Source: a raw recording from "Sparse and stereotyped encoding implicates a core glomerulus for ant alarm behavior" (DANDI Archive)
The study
The authors image odour-evoked calcium signals in the antennal lobe, the brain's first smell centre, of living clonal raider ants (Ooceraea biroi), and ask how alarm pheromones are represented across its glomeruli and how alike this is between individuals.

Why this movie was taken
It is one of many recordings, in which ants received alarm pheromones, general odorants or a control. Here a worker 98-104 days into adulthood, from the unilateral alarm pheromone experiment, gets paraffin oil alone (negative control) from 2.3 to 7.3 s. Olfactory sensory neurons express GCaMP6s (brighter when calcium rises); their axons end in the glomeruli. Two-photon imaging of the right antennal lobe; up is lateral, right is anterior. 40 volumes, about 1.2 s apart, 0 to 47.18 s; 0.385 µm per pixel. Each frame is a maximum projection of 8 of 33 planes (35-140 µm deep, 15 µm apart), so depth is lost. Left: fluorescence, dim planes brightened. Right: rise over the first two volumes, black 0% or less, white +150%; falls are not shown. Sideways shifts were corrected; depth drift and bleaching were not, and movement can cause speckle, patches or bright edges.

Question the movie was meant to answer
Does fluorescence in the antennal lobe change when paraffin oil alone is given, and if so, where and when?

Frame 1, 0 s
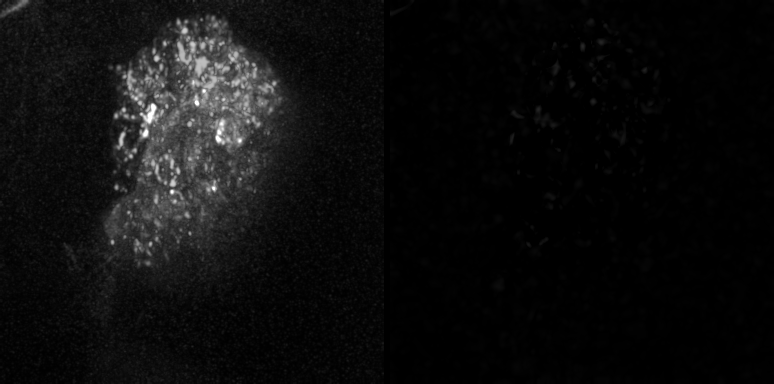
The antennal lobe is at rest here, about two seconds before the control stimulus. Olfactory sensory neurons in the antenna send their axons into it and end in glomeruli, small knots of synapse where they contact projection neurons and local interneurons. In insects generally, neurons with the same receptor converge on the same glomerulus, so an odour becomes a pattern of active glomeruli; clonal raider ants have roughly 500. When a receptor is activated, the neuron fires, calcium enters its terminals and GCaMP6s brightens, so this signal reports sensory input rather than the lobe's output.

Resting GCaMP6s already outlines the lobe, with dense bright puncta laterally and dimmer, more diffuse neuropil medially. The puncta are probably axon swellings or terminals, and some form partial rings, perhaps the rims of glomeruli. Their brightness mixes reporter level, axon density and resting calcium, so it does not by itself mark active glomeruli.

The rise map holds only faint, scattered flecks and no filled glomerulus. Since this volume is half of its own baseline, that is expected; the flecks probably reflect noise or slight movement. Paraffin oil, the odour solvent, will test whether solvent or airflow alone excites these axons.

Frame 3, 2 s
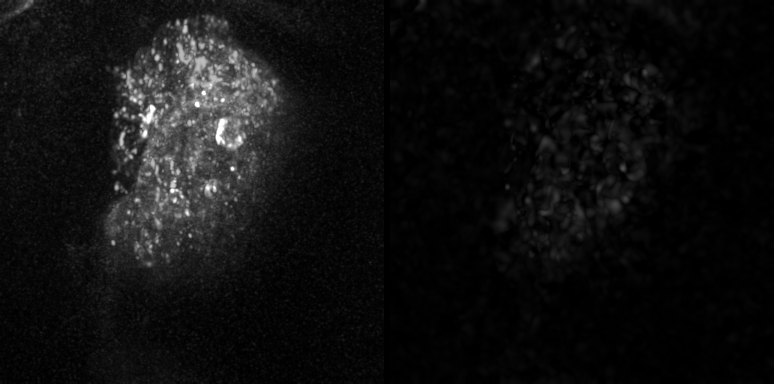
The lobe shows no clear sensory response as the paraffin oil control begins; the tissue has probably shifted slightly in depth. The third volume is taken about when the valve opens, so it leaves little time for vapour to reach the antenna and calcium to build up in the terminals.

A weak, patchy rise now spreads through the central and medial neuropil, but a fainter version was present at 1 s, before the stimulus. It forms crescents and small patches rather than one filled glomerulus. Meanwhile, axon terminals come and go: a partial ring on the anterior side becomes sharper and brighter, while a ring of puncta in the medial half loses its outline. Movement through the widely spaced planes explains these opposite changes better than firing, though a small calcium change cannot be excluded. The sharper ring modestly supports the idea that terminals line a glomerular rim. This early rise should not be credited to the solvent.

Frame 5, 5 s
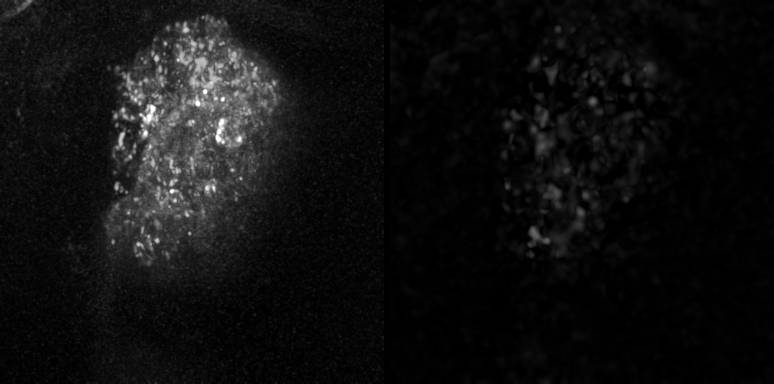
About two and a half seconds into the paraffin oil, the sensory axons show no clear odour-like response, but it is too early to rule one out. In this same ant, an anterior site is already bright within 1.3 s of 4-methyl-3-heptanol onset, whereas two glomeruli that respond to 4-methyl-3-heptanone have barely begun to rise by this moment. Here, small scattered rises change places: a band along the lateral-posterior border appears at 4 s and has largely faded by 5 s, while patches strengthen in the posterior and medial neuropil.

The most persistent rise, at the medial end, lasts for two volumes and coincides with a cluster of terminals becoming a sharper partial ring. Meanwhile, the anterior ring loses part of its outline and a punctum medial to it disappears. Such opposite changes again favour a depth shift, with terminals entering and leaving the sampled planes. A weak solvent or airflow response remains possible at the medial end or in the posterior patch; a rise that builds and holds whatever the tissue does would support it.

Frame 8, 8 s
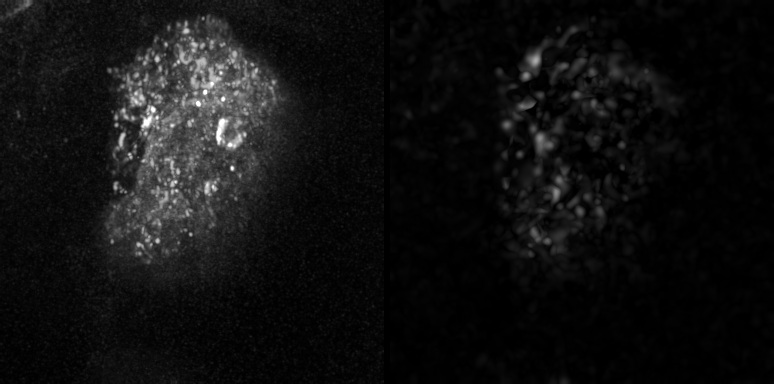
One small posterior patch is now the best candidate for calcium entry during the oil, although the sensory axons give no response that can be told clearly from movement. At 6 s the lobe briefly returns to nearly its starting depth: the terminals look as they did at 0-1 s, and rises collapse across the lobe. The medial rise falls with them, from about 45% to 14%, and recovers to about 39% by 8 s, so tissue position explains it better than a steady solvent response.

The posterior patch does the opposite. It climbs from about 36% at 5 s to 49% at 6 s, when it is the strongest site in the lobe, and holds just over 50% to 8 s. It is about 7 µm across, close to the 5-6 µm sites that 4-methyl-3-heptanone drives in this ant, but only about half as bright. It also lies beside a bright cluster of terminals, where a small local shift could make a false rise.

The lateral-posterior border is still weak at 6 s and then grows to about 80% by 7-8 s as the lobe moves away from its starting depth again. Its narrow, edge-hugging shape suggests tissue crossing the lobe's boundary. Whether the patch now decays will help separate firing from drift.

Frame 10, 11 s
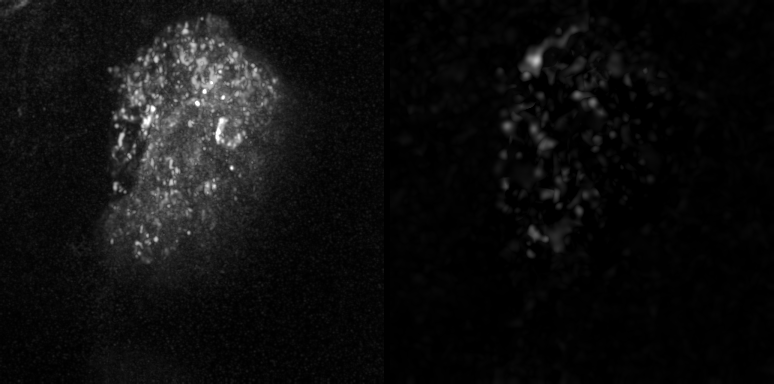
The posterior patch begins to fade nearly four seconds after the oil stops, and the sensory axons remain without a clear odour-like response. The patch holds just over 50% to 10 s, then falls to about 36% at 11 s. That course would suit weak calcium entry during the oil followed by clearance, but it does not settle the test set earlier, because the faint, widespread rises of 8-10 s thin out in the same volume, especially in the anterior and medial neuropil. So many unrelated sites fading together points to the lobe shifting in depth rather than to one receptor class falling silent.

The lateral-posterior border rise instead persists as a compact core with a tail along the lobe's edge. Persistence alone does not rule out firing: in this ant, glomeruli driven by 4-methyl-3-heptanone are still at full strength this long after the odour ends. The border's edge-hugging shape, and its drop at 6 s when the lobe neared its starting depth, make displacement the likelier cause. The anterior ring again loses part of its rim, consistent with continued drift.

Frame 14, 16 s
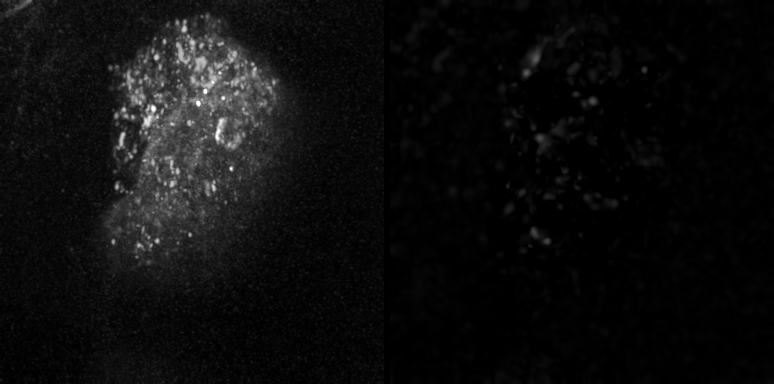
The lobe probably moves abruptly back toward its starting depth at 16 s, and the sensory axons still show no clear odour-like response. From 11 to 15 s most raised sites hold nearly the same arrangement. Then, within one volume, the lateral-posterior border rise falls from about 90% to 35% and the scattered rises across the lobe thin out with it. In this ant, glomeruli driven by 4-methyl-3-heptanone fade over several seconds, so a shared loss within one volume is better explained by movement.

The terminals support this. Elongated lateral terminals that were distinct at 0-1 s and at 6 s reappear, and the medial partial ring lost at 2 s becomes visible again. Rises measured against the first volumes should shrink when the tissue nears its first position, which weakens the case for delayed activity at the border.

The posterior patch had mostly faded before this movement. It drops to about 20% by 13 s, recovers slightly at 15 s and is about 20% at 16 s. At 6 s, when the lobe was also near its starting depth, the patch was near 50%, so depth alone does not obviously explain it. A weak, passing calcium signal there remains possible. Because falls are not shown, the dark map cannot tell whether other axons are below baseline.

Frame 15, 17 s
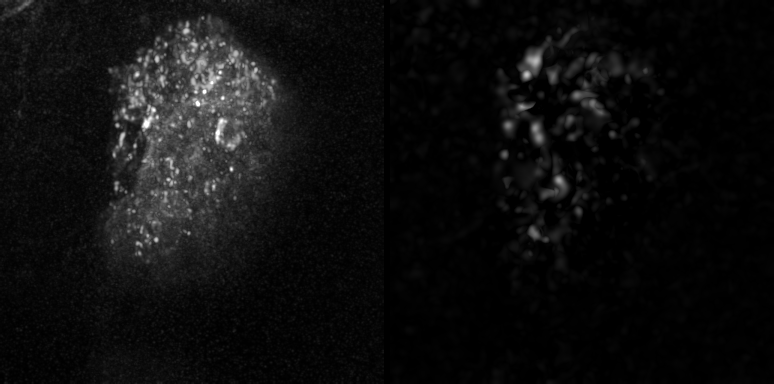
The lobe probably leaves its starting depth again after the brief return at 16 s, and the sensory axons still give no clear odour-like response. The elongated lateral terminals shared with the first volumes are lost, and compact puncta like those seen before 16 s take their place. In the same single volume, rises return across the lobe: the lateral-posterior border regains its bright core and tail, the posterior patch becomes a two-lobed streak beside the bright terminals, and a crescent forms in the medial half near a group of puncta.

The border's drop and recovery on successive volumes strengthens the case for displacement. Firing would have to stop and restart at many unrelated sites together, whereas GCaMP6s usually fades over a second or more. The streak's change of outline suggests that different tissue now lies in the sampled plane, so it is no longer good evidence for the earlier patch. An off-response to the oil beginning nearly ten seconds after the valve closed is also unlikely, though spontaneous activity at one site cannot be excluded. The cause of movement is not visible; muscle contraction or haemolymph pumping are possibilities.

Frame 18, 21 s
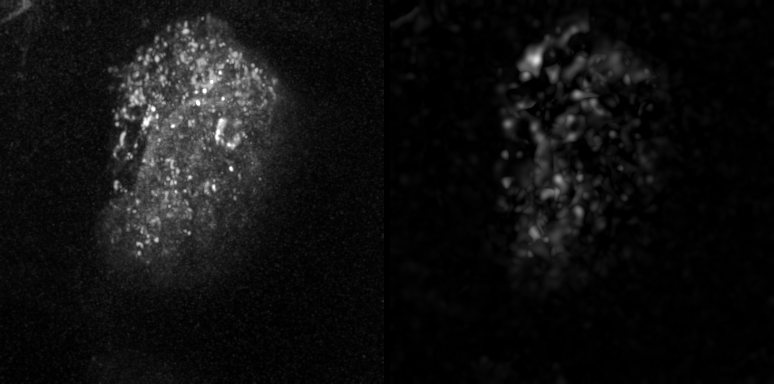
The sensory axons still show no clear odour-like response, while a weak rise spreads through the posterior and medial neuropil, probably because the lobe is shifting gradually in depth. The lateral-posterior border core stays nearly unchanged, so the 16 s dip looks like a brief excursion from a longer-lasting displacement.

The posterior streak's two lobes soften into a longer, fainter band, and the medial crescent breaks up at 18 s before a broader scatter of rises fills in by 21 s. No compact glomerulus stands out. A few medial puncta sharpen over the same volumes, as expected if terminals enter the sampled planes. A bright structure beyond the lobe's lateral-posterior edge also shifts and appears faintly in the rise map, which supports movement of the surrounding tissue.

A slow increase in background calcium could also produce the diffuse part. About 13 seconds after the oil stopped, though, a delayed response to it is unlikely.

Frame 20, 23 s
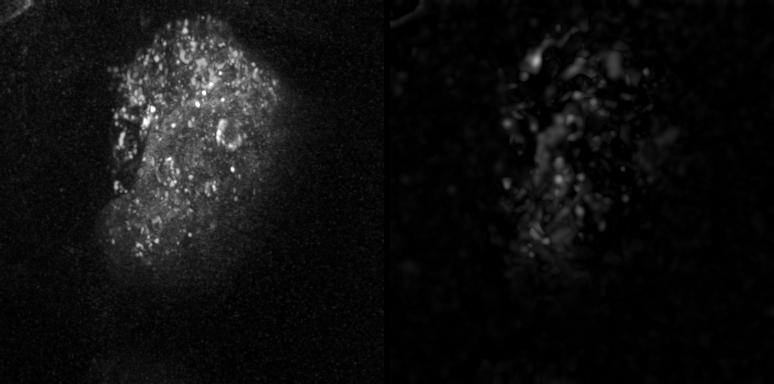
The sensory axons still show no clear odour-like response, and the lobe probably shifts abruptly in depth between 22 and 23 s. Little changes at first, apart from a faint lateral-anterior patch strengthening into an arc at 22 s. One volume later that arc shrinks, the lateral-posterior border core narrows and the brightest medial spots weaken, while a smooth band broadens through the posterior-central neuropil.

The terminals reorganise in the same volume: scattered medial puncta give way to a clear partial ring, and the anterior ring's rim becomes more complete. A medial ring lost its outline around 2 s. If this is the same one, the lobe may be moving back toward its starting depth, which would also explain the weaker rises, though the new band shows the match is incomplete.

Ring-shaped terminal arrays at two sites further support axons lining glomerular rims. Neither ring's interior fills with signal, so their sharpening is not evidence of odour-driven calcium entry.

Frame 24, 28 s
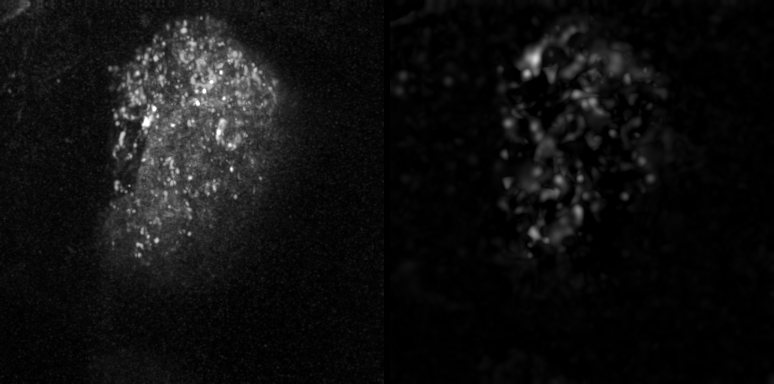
The sensory axons still show no clear odour-like response, and the lobe probably drifts away, in uneven steps, from the depth it reached at 23-24 s. At 24 s the terminals come a little closer still to their starting arrangement and the lateral-posterior border core is at its weakest since 16 s. The medial partial ring then loosens at 25 s, is clearer again at 27 s and breaks up at 28 s. Over the same volumes the smooth posterior-central band frays, shrinking to a small patch by 28 s, while spots at the medial end strengthen. The possible return toward the starting depth suggested at 23 s was therefore not sustained.

By 28 s the anterior ring has lost much of its rim and the border core is broader and brighter. Faint spots also appear outside the lobe on the posterior side, where tissue movement is likelier than glomerular input.

One compact rise at the anterior edge appears at 24 s and weakens by 27 s, a time course that spontaneous calcium entry could produce. It coincides with the depth shift, however, and comes about 17 s after the oil stopped, so a solvent response is unlikely.

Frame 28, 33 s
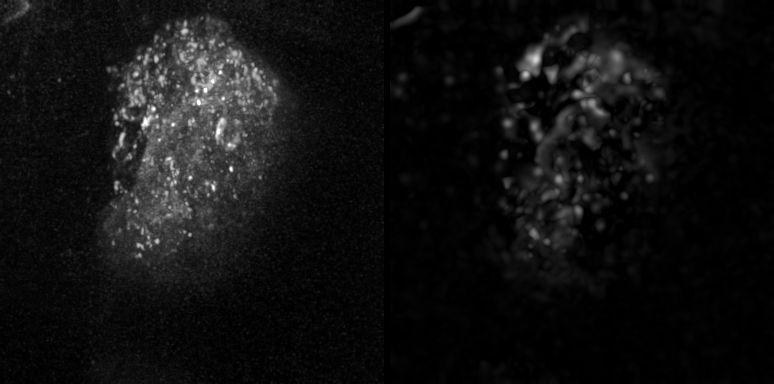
The sensory axons still show no clear odour-like response, and the lobe probably keeps shifting in depth while also moving back and forth slightly. By 33 s the terminals resemble their first arrangement less than at any earlier volume. A central crescent beside a pair of puncta is bright at 30 s, weak at 31 s and bright again at 33 s, while the lateral-posterior border core barely changes. Movement explains this flicker more simply than repeated firing, although spontaneous activity at that one site cannot be excluded.

The posterior-central band that had shrunk by 28 s extends again into a long, smooth curve by 33 s. It crosses several terminal clusters rather than filling a compact glomerulus. The medial partial ring that accompanied the band at 23 s does not clearly return, so the lobe has probably not regained that depth.

The bright structure beyond the lobe's lateral-posterior edge weakens in the rise map at 30 s and is strongest at 33 s, which supports continuing tissue displacement. A faint rise also spreads at the medial end. About 25 s after the oil stopped, neither is likely to be a solvent response.

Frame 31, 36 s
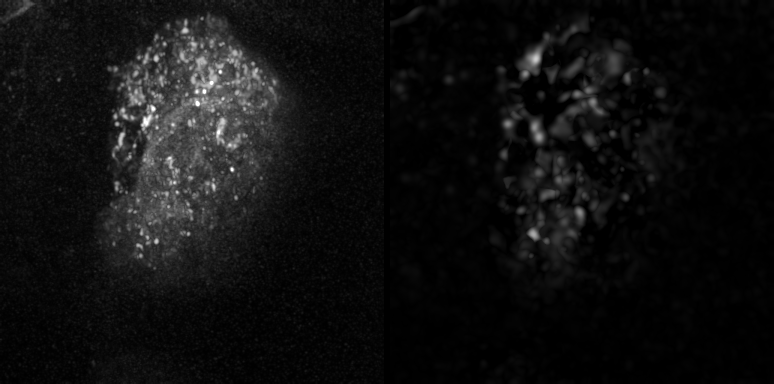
The sensory axons still show no clear odour-like response, and the lobe probably keeps changing depth. The smooth posterior-central band breaks into separate patches at 34 s and does not re-form by 36 s. As it goes, the diffuse central neuropil gains a clearer, curved lateral edge against the puncta-rich lateral part. This may be the boundary between two groups of glomeruli or axon tracts coming into a sampled plane, which would make the band a displaced tissue edge rather than an active glomerulus.

A broad lateral-anterior rise peaks at 34 s and fades by 36 s. Spontaneous calcium entry could follow that course, but the rise has no compact glomerular outline and other anterior rises thin with it, so drift is likelier. Meanwhile, a two-lobed spot on the posterior side brightens and the lateral-posterior border core persists.

The structure outside the lobe, which had been strengthening until 33 s, now weakens, so tissue displacement there is partly reversing. Nothing here relates in time to the oil, which stopped nearly 29 s ago.

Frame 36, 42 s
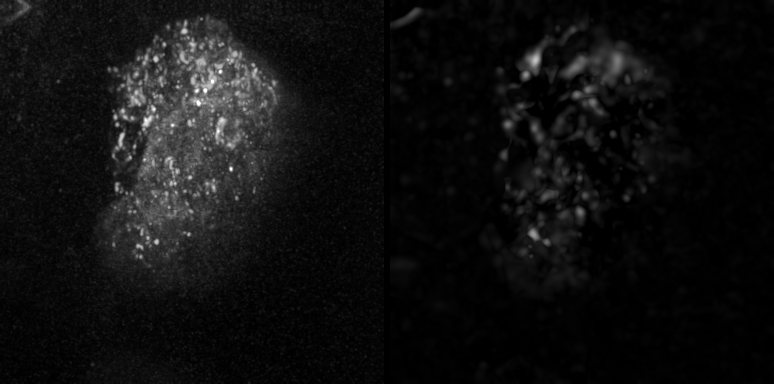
The sensory axons still show no clear odour-like response, and the lobe probably stays near one displaced depth with only small movements. From 36 to 42 s the terminals change little between volumes and come no closer to their starting arrangement. The broad lateral-anterior rise, which had faded by 36 s, widens from 38 s, contracts at 41 s and spreads again at 42 s. With the lobe this steady, repeated spontaneous calcium entry becomes a fairer explanation for the waxing and waning. Small depth changes remain likelier, because the rise lacks a compact glomerular outline and other sites flicker too.

The terminals still reorganise slightly: the curved edge of the central neuropil becomes less distinct after 36 s, while the anterior ring's rim and a small posterior ring become more complete. The posterior two-lobed spot weakens, and the lateral-posterior border core persists. The structure outside the lobe brightens again, so the reversal of displacement seen at 36 s was temporary. A faint, diffuse medial rise at 42 s, about 35 s after the oil stopped, is unlikely to be a solvent response.

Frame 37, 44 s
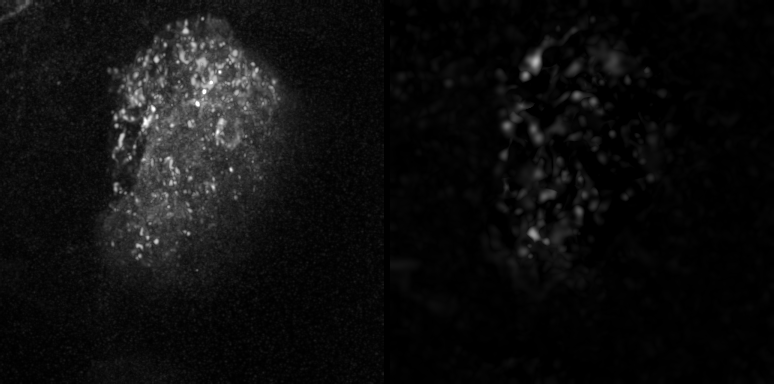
The sensory axons still show no clear odour-like response, and within one volume the lobe probably steps to a new depth. The broad lateral-anterior rise falls from about 27% to 10%, the diffuse medial rise thins, and the structure outside the lobe almost vanishes from the rise map. Fluorescence across the whole lobe drops by about 4% at the same moment, and the anterior ring dims with it. Bleaching would be gradual, so a sudden shared loss fits tissue leaving the sampled planes.

The curved lateral edge of the central neuropil becomes clearer again, as at 36 s, when a faded lateral-anterior rise also accompanied a weaker outside structure. The terminals as a whole, however, match 36 s no better than they did at 42 s, so the lobe has not simply returned to that position. The parallel losses tie the lateral-anterior rise to tissue position and weaken the case for repeated spontaneous calcium entry, although GCaMP6s could lose part of a real signal in 1.2 s.

The lateral-posterior border core and the bright medial pair barely change, so the lobe is still displaced from its start. The small posterior ring becomes less complete, probably as terminals leave the sampled planes. About 36 s after the oil stopped, none of this suggests a solvent response.

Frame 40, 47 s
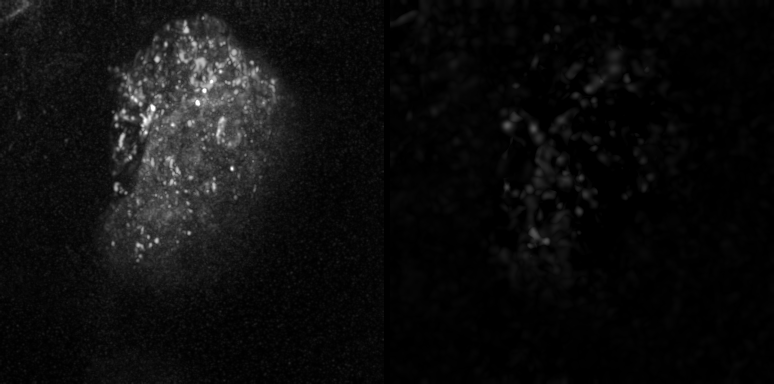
The sensory axons end the recording without a clear odour-like response, and the lobe probably moves abruptly in the last volume. The lateral-posterior border core, nearly steady through 46 s, falls from about 80% to 10% by 47 s, while the medial pair and many scattered rises weaken with it. The terminals also look somewhat more like the first volumes again, as they did at 6 and 16 s, so the lobe has probably moved part of the way back toward its starting depth. A lasting return is not established, because the movie ends here.

The lateral-anterior rise narrows at 45 s, broadens at 46 s and fades at 47 s. The outside structure, however, reappears at 45 s and stays, so the link between them suggested at 44 s was too simple; the lobe and surrounding tissue probably move partly independently.

Overall, most rises strengthen as the lobe leaves its starting depth and shrink when it nears it, so paraffin oil alone evokes no clear glomerular response here. Persistence after the oil is not itself proof of movement, because this ant's 4-methyl-3-heptanone responses also outlast the odour. The posterior patch between 5 and 10 s is the one candidate for a weak response. Others hidden by drift, and any decreases, cannot be excluded.

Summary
Olfactory sensory neurons carry odour signals from the antenna to antennal lobe glomeruli. When they fire, calcium enters their terminals and GCaMP6s brightens, so this movie reports sensory input rather than lobe output. At 0 s resting reporter outlines dense lateral puncta and more diffuse medial neuropil. Weak, patchy rises begin by 1 s, before paraffin oil (2.3-7.3 s), and most change place while it is on.

A lateral-posterior border rise comes and goes, grows by 7-8 s and lasts far beyond the oil. It drops at 16 s, returns at 17 s and nearly vanishes at 47 s, as many other rises weaken too. At 6 and 16 s, and partly at 23-24 and 47 s, the terminals look more like the first volumes, and rises shrink; around 33-35 s they look least like them, and rises are widest. The lobe therefore probably shifts in depth, both gradually and abruptly, and this explains most changes better than firing. One posterior patch behaves differently, and spontaneous calcium entry at single sites remains possible.

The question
Fluorescence does change, but no clear response to paraffin oil appears. Most rises during the oil follow the lobe's position: a medial rise falls from about 45% to 14% at 6 s with the oil still on, when the lobe is back near its starting depth, then recovers. The exception is a patch about 7 µm across in the posterior neuropil. It is near 50% from 6 to 10 s, even at 6 s, and falls to about 20% by 13 s. It could be a weak response, or a local shift beside a bright cluster of terminals.

For comparison, 4-methyl-3-heptanone makes two sites in this same ant, 5-6 µm across, rise to about 100% and stay bright until about 25 s. Nothing here is as compact, strong and steady while independent of tissue position. Paraffin oil recordings from two other ants also show widespread rises that appear or vanish abruptly as the lobe moves.

The movie answers the question partly: it argues against a strong, sustained glomerular response, but drift could hide a weak one, decreases are not shown, and widely spaced planes could miss a small glomerulus. Repeating the control in this ant would show whether the posterior patch returns with the oil.

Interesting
1. Terminals form partial rings, most clearly on the anterior side (4 and 8 s) and at times in the medial half (0-1 and 23-24 s). Sensory axons may line glomerular rims and leave the cores to other neurites. Confidence is moderate, because projection can create apparent rings. Finely spaced stacks with a synaptic counterstain would test it.

2. A curved edge separates puncta-rich lateral neuropil from smoother central neuropil, clearest at 36 s. It could divide glomerular clusters fed by different axon tracts, or only mark a change in depth. The edge is convincing, its identity uncertain. Tracing axons from the antennal nerve in a high-resolution stack would decide.

3. Rises fall together at 6, 16 and 47 s, each time as the terminals come to look more like the first volumes, and recover within a volume or two after the first two falls. The lobe may be held displaced and briefly slip back, perhaps through muscle contraction or haemolymph pumping. Movement is likely; its cause is a guess. Faster imaging with a calcium-insensitive marker, alongside video of the body, would separate movement from calcium and seek its source.

